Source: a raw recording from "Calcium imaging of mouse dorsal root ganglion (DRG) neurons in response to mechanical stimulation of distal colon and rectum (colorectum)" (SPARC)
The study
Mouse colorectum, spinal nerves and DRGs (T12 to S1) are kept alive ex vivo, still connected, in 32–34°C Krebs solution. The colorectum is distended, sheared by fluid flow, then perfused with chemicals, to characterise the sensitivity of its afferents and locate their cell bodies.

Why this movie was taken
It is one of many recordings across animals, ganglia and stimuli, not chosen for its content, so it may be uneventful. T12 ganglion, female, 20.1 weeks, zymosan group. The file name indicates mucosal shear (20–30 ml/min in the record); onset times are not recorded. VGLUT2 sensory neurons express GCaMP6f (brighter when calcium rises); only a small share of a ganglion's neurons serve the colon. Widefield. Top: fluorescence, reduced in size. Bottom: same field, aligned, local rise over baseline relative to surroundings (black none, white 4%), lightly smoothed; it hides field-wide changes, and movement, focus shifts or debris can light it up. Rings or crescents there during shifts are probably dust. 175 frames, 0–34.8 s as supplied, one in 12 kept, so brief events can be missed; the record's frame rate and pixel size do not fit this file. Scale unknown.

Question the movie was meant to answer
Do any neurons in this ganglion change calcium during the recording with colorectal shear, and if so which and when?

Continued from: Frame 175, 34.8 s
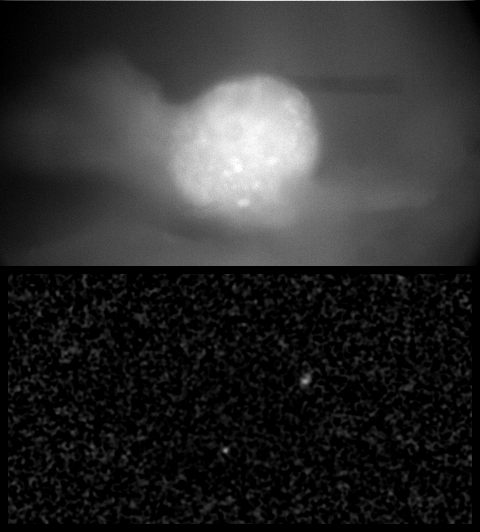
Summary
Mouse sensory neurons with somata in this T12 ganglion carry spikes from peripheral tissue toward the spinal cord. Spikes that invade a soma open calcium channels, so GCaMP6f brightens, then dims as pumps and buffers clear the calcium. Most of the ganglion stayed quiet; six compact sources, each about 1–2% on the local-rise map, came and went. An upper-middle neuron fired one burst at 6.0–9 s, peaking near 7.0 s. Two right-margin neighbours fired separately: the lower at 14.2–16.2, 17.2–19.4 and 30.4–32 s, the upper at 18.2–20.4 s, briefly at 22.4 s and at 25.4–27.6 s. A soma near the lower margin fired repeatedly, mainly at 12.0–12.6, 15.6–18.6, 23.0–24.6, 28.4–29.2 and 31.4–32.6 s. A soma beneath the bright cluster was raised at 20.6–23.2 s, weakly at 30.2–31 s, and strongly from 33.0 s to the end, alongside an upper-right neuron raised from 32 s. The ganglion moved by under 1% of its width, far too little to produce signals of this size at these sites. Faint lower-left and left-margin patches stay unresolved.

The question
Partly. Six neurons very probably change calcium, each well above anything seen at quiet places in the ganglion: upper-middle (peak 7.0 s), lower right-margin (14.6, 17.8 and 31.2 s), upper right-margin (18.6, 20.0 and 27.0 s), lower-margin (repeatedly), beneath the cluster (21.0 and 33.6 s) and upper-right (32–34.8 s). Whether shear caused this is not shown: no onset time is recorded and they do not start together. In a distension recording of the same field, the upper-middle, lower right-margin and lower-margin cells are active too, and the first two also fire in the other recordings checked from this ganglion. These are therefore not selective for shear and may fire spontaneously; in mouse, afferents answering both stimuli are described only in the pelvic pathway, whereas T12 lies in the splanchnic range, and mucosal afferents are usually silent at rest (PMC6288476). The upper-right, upper right-margin and beneath-cluster cells stayed silent in that distension recording, so they are the better candidates for shear, but they were also silent in the other shear recording, made at a different focus. Durations rest on the supplied times; if this was run at the 100 frames/s of a similar published preparation (PMC6513768), they would be about 40% shorter.

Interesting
1. The two right-margin neighbours overlapped at 18.2–19.4 s but mostly fired apart: the lower alone at 14.6 and 31.2 s, the upper alone at 20.0 and 27.0 s. Strong coupling between them is therefore unlikely, although colonic inflammation increases gap-junction coupling among satellite glia in mouse DRG (PMC4602093). Confidence is moderate. Full-rate traces, then gap-junction blockers, would test for weak coupling.

2. The upper-middle, lower right-margin and lower-margin somata keep firing across recordings with different stimuli, which could mean ongoing activity, perhaps promoted by zymosan. About 5% of DRG neurons fluctuated without stimulation in one in vivo study (PMC5898788), so some would be expected anyway. Confidence is high that the sources are real and low on the cause. Recordings without stimulation, before and after cutting the peripheral nerve, compared with saline animals, would show where it begins.

3. The brightest somata never gave a matching signal; the lowest bright one stayed steady within about 1%. They may be healthy but silent, hold more indicator, or have high resting calcium from damage. The lack of detectable transients is fairly certain; the reason is a guess. Potassium depolarisation or nerve stimulation would test responsiveness, and a ratiometric calcium dye would measure resting calcium.

